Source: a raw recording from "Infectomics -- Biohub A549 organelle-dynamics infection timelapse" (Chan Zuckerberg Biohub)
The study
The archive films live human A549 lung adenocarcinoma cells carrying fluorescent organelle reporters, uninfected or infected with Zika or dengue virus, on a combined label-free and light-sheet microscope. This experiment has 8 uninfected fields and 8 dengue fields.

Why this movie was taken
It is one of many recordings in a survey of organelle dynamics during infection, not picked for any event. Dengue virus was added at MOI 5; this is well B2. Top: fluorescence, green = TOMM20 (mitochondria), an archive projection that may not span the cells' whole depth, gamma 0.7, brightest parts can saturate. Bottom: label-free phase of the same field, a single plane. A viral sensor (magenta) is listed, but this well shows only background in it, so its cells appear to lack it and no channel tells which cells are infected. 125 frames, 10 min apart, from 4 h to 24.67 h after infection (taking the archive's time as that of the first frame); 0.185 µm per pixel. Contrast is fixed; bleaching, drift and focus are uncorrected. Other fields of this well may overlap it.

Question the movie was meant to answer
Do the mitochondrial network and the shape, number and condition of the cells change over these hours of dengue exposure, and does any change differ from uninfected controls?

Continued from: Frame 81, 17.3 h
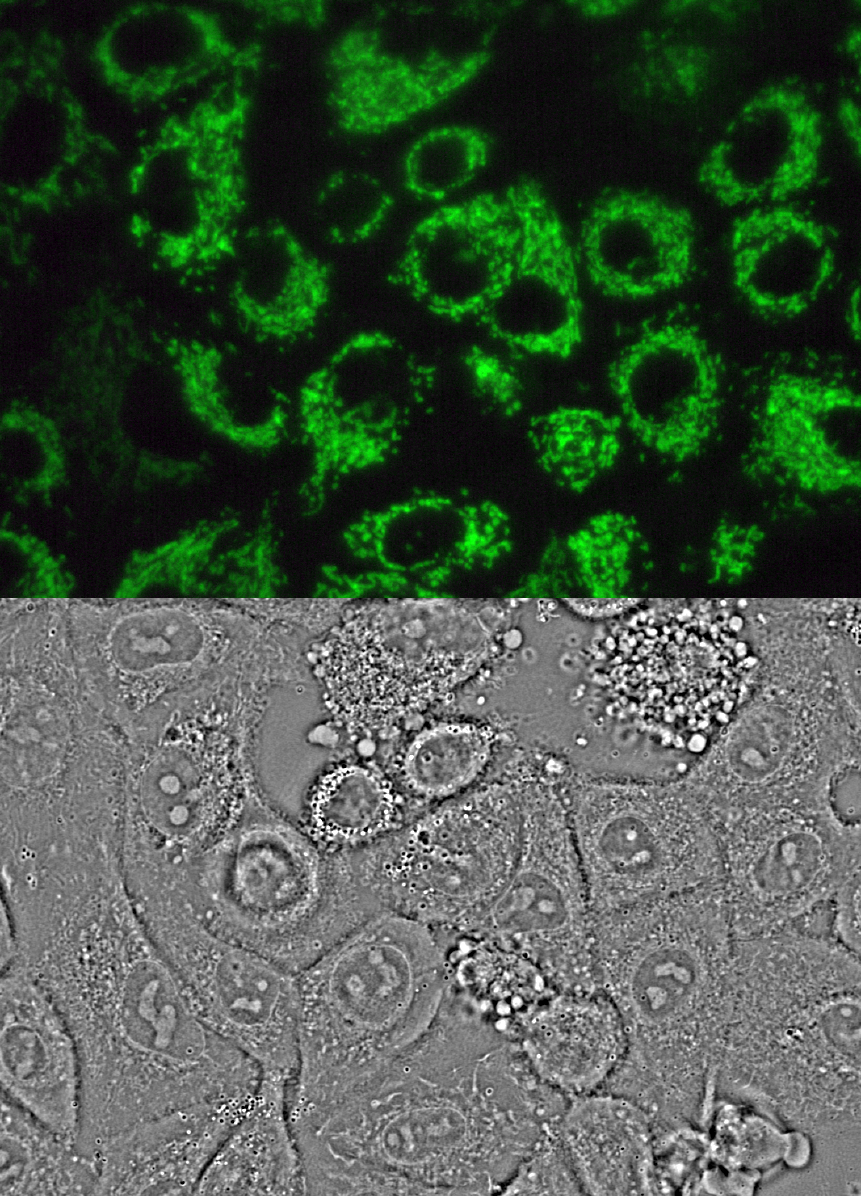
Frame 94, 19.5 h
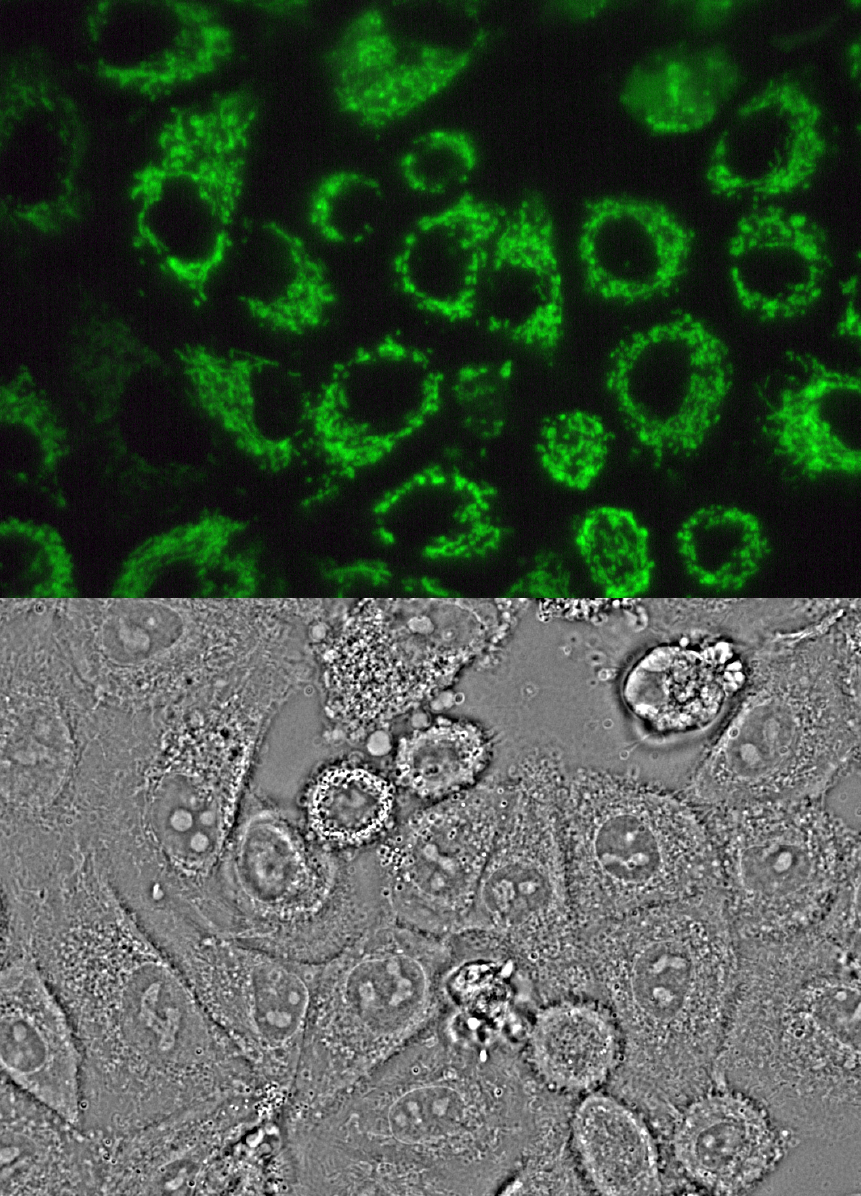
Two cells continue to die while a third returns to interphase. The round cell at the lower right becomes one smooth-edged cell by 17.7 h, with mitochondria ringing a clear centre, then flattens and shows a nucleus, which supports blebbing cytokinesis. No sister is identifiable; it may lie beyond the nearby field edge, and failed cytokinesis remains possible.

The remnant of the close pair's right-hand cell loses its compact mitochondrial mass. Its TOMM20 dims and scatters by 18.8 h as its blebs give way to jagged debris, while its surviving neighbour regains a full mitochondrial ring. The large dying cell compacts into a rounded body by 19.2 h, with diffuse TOMM20, probably late apoptosis or secondary necrosis. The signal's return argues against protein loss as the sole cause of its earlier dimming. A further cell becomes granular at the lower edge by about 19.5 h.

The small cell beside the remnant, the slow daughter of the 7.7 h division, stays round with scattered mitochondria. It rounded only about 9 h after its birth, too early for most A549 cells to divide again, so stress is likelier than delayed mitosis; its oval sister shows the same scatter. Nearby networks look more beaded at 19.5 h, but so do uninfected ones.

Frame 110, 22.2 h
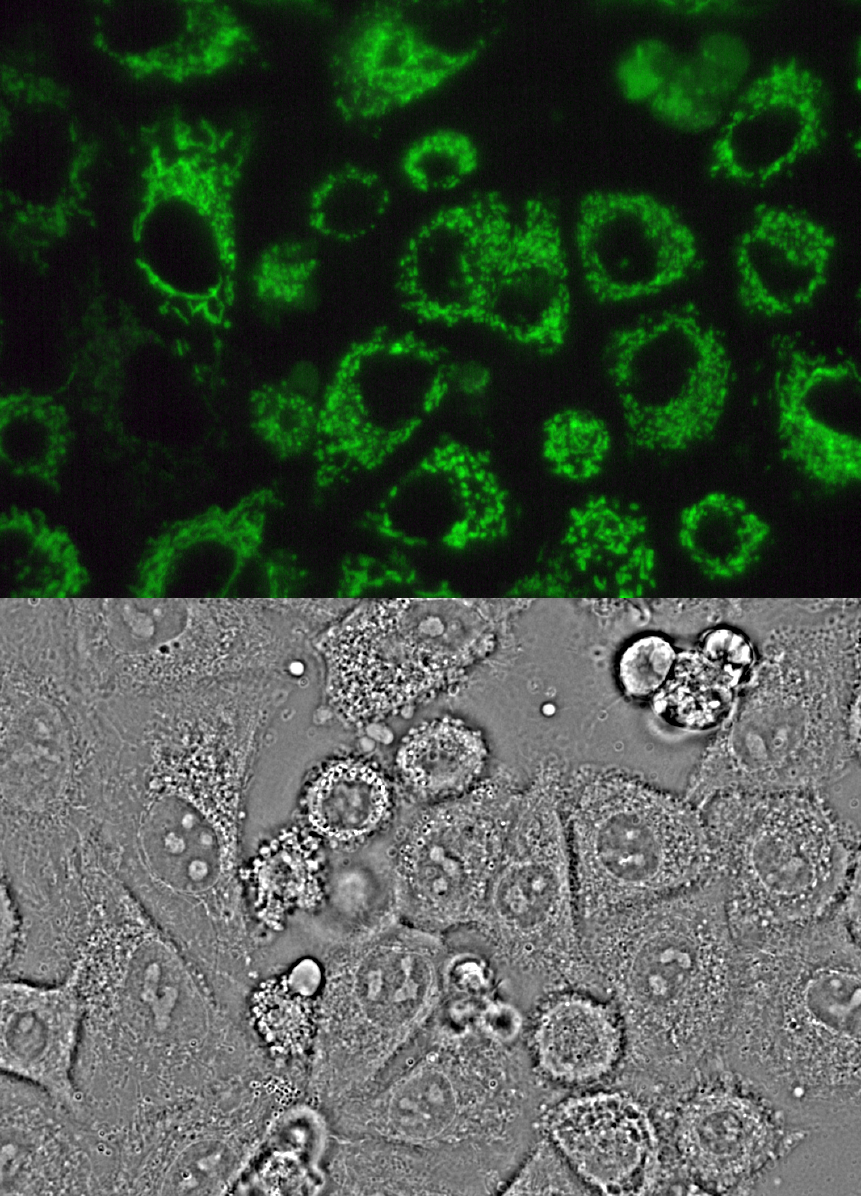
Cell death resumes and spreads. Two flat neighbours, the one carrying the ringed body and the cell beside the close pair's survivor, are still spread at 20.8 h and are both contracting at 21.0 h; by 21.2 h both are blebbed masses, again suggesting apoptotic actomyosin contraction. Their mitochondria still formed extended networks at 20.8 h, so overt fragmentation did not precede collapse by long; TOMM20 then packs into dim, granular clusters. By 21.7 h a smooth sphere about 13 µm wide, nearly free of TOMM20 signal, sits beside the first. It matches the ringed body in size, so it is probably that rounded cell, freed or shifted as its host collapsed; inner cells of cell-in-cell structures can escape alive [PMC10907354]. Another dying cell blebs at the lower edge.

The earlier large dying cell swells into smooth lobes with diffuse TOMM20, consistent with membrane failure and secondary necrosis.

The oval cell at the lower right, rounded since 17.2 h, becomes strongly vacuolated from 21.0 h with coarse, scattered mitochondria, probably stress. The small round cell beside the remnant, its sister, remains undivided. The vacuolated cell keeps clear filaments, so fragmentation is not shared. No division completes here, although cells in uninfected fields still divide; those fields show only one collapse, at 18.8 h.

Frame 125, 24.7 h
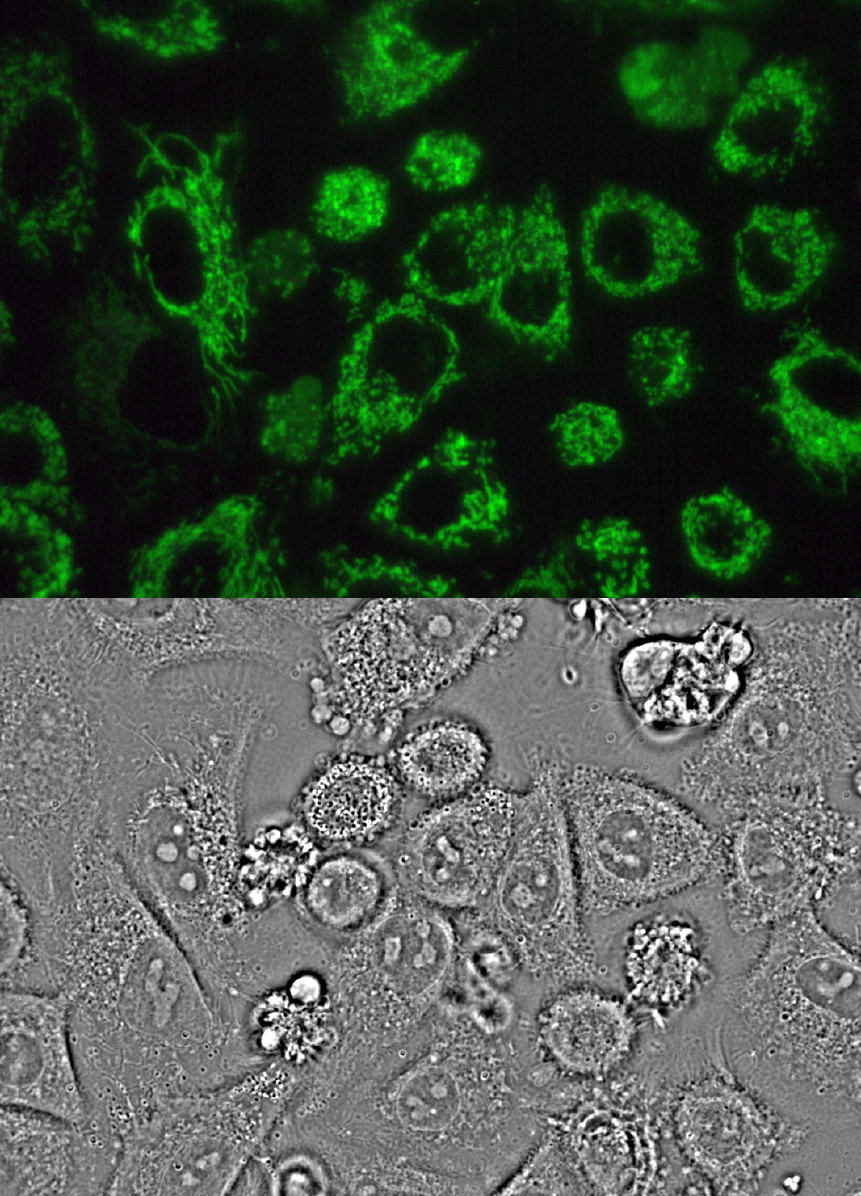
Death continues to the end of the movie, one cell at a time. The large flat cell above the long-rounded cell keeps its nucleus and extended network until 23.8 h, then within 10–20 minutes is a shrunken, blebbed mass with scattered mitochondria, again consistent with apoptosis rather than prolonged fragmentation beforehand. In the two earlier collapsed cells TOMM20 becomes dim and diffuse, suggesting late apoptosis or secondary necrosis.

The larger vesicle-packed round cell loses its nuclear clearing by 23.8 h as mitochondria fill the sphere; this could be mitotic entry, but stress rounding fits too. The long-rounded cell remains undivided, about 8 h after its mitochondria scattered. A large vacuole appears in one of the paired central cells by 23.7 h, displaces mitochondria and is gone by 24.5 h, possibly a macropinosome or engulfed debris. The smooth sphere beside the collapsed cell comes into focus and shows a small cluster of mitochondria from 23.8 h, so it is a rounded cell rather than a bleb.

The left-hand vacuolated cell has long filaments at 24.7 h, so fragmentation is not universal. Repeated late death is clear here and rare in three uninfected fields, which points to dengue, though no signal marks the dying cells as infected.

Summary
A549 cells form a crawling, dividing epithelial sheet, and TOMM20 outlines mitochondria that reorganise with cell shape and the cell cycle. From 4 to about 10 h several cells round and divide (for example at 4.2, 4.5, 7.2 and 7.7 h). Their mitochondria scatter as short pieces, pass to both daughters, then gather into rings or crescents around re-forming nuclei. Mitotic Drp1-driven fission, followed by fusion and microtubule transport, probably explains this. Cells then crawl into the largest gap (11.7–12.3 h), and the vesicle-packed cell divides by 14.0 h.

From 16.7 h the balance shifts toward death. Two flat cells collapse by 17.2 h, one blebs at the lower edge from about 19.5 h, two neighbours collapse together at 20.8–21.2 h, and another by about 24.0 h. Abrupt contraction and blebbing suggest apoptosis; later swelling and diffuse TOMM20 suggest secondary necrosis. Other cells stay round without dividing: both vesicle-packed daughters, and a daughter of the 7.7 h division from about 16 h, whose sister turns oval and vacuolated. Many survivors stay spread, with nucleoli and networks ranging from beaded to long filaments.

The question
Partly. Cell number and condition change and differ from controls. At least six cells die here after 16.7 h, and another field of the same dengue well also accumulates many blebbed bodies, whereas three uninfected fields filmed on the same schedule show one clear collapse (18.8 h) and keep dividing to 21–23 h. Here no division clearly completes after 14 h, apart from a probable one at 17.3 h. Because the fields share wells, this is in effect one dengue well against one control well, and infected cells are not identified, so dengue is the likely but unproven cause.

The mitochondrial network also changes, but not distinctively. Connected stretches shorten by about 29% between the first four and last four hours; uninfected fields shorten by 32–41%. Dimming, focus and crowding may contribute. TOMM20 signal averaged over the field falls by about 40%, against 0–15% in controls, which combines cell loss, any bleaching and any real loss per cell. Dengue protease can cleave mitofusins and impair fusion in A549 cells at 24 h [PMC4696832], but no dengue-specific fragmentation is seen here.

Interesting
1. Flat cells collapse within 10–20 minutes while their networks are still extended. Death may therefore not require prolonged mitochondrial fragmentation. I am confident of the sequence at 10-minute sampling, but not of the mechanism. Faster imaging with caspase-3, cytochrome c release and membrane-potential reporters, with and without a caspase inhibitor, plus post-hoc dengue NS3 staining, would test it.

2. A ringed, rounded body about 13 µm wide accompanies the spindle cell from 4 h, reappears over one daughter after mitosis, and a matching sphere appears beside that daughter when she collapses near 21 h. It may be a cell-in-cell pair whose inner cell outlived its host, or a cell lying on top. I am confident that the body is separate from the nucleus, less so of its continuity and position. Membrane labels and three-dimensional imaging would settle it.

3. The blebbed cell near the top survives throughout, cycling between contraction and re-expansion, and shows a nucleus at 24.7 h. Blebbing alone therefore does not predict imminent death here. It may reflect weak membrane–cortex attachment or high contractility. I am sure it persists, unsure why; ROCK or myosin inhibition and ezrin imaging would help.

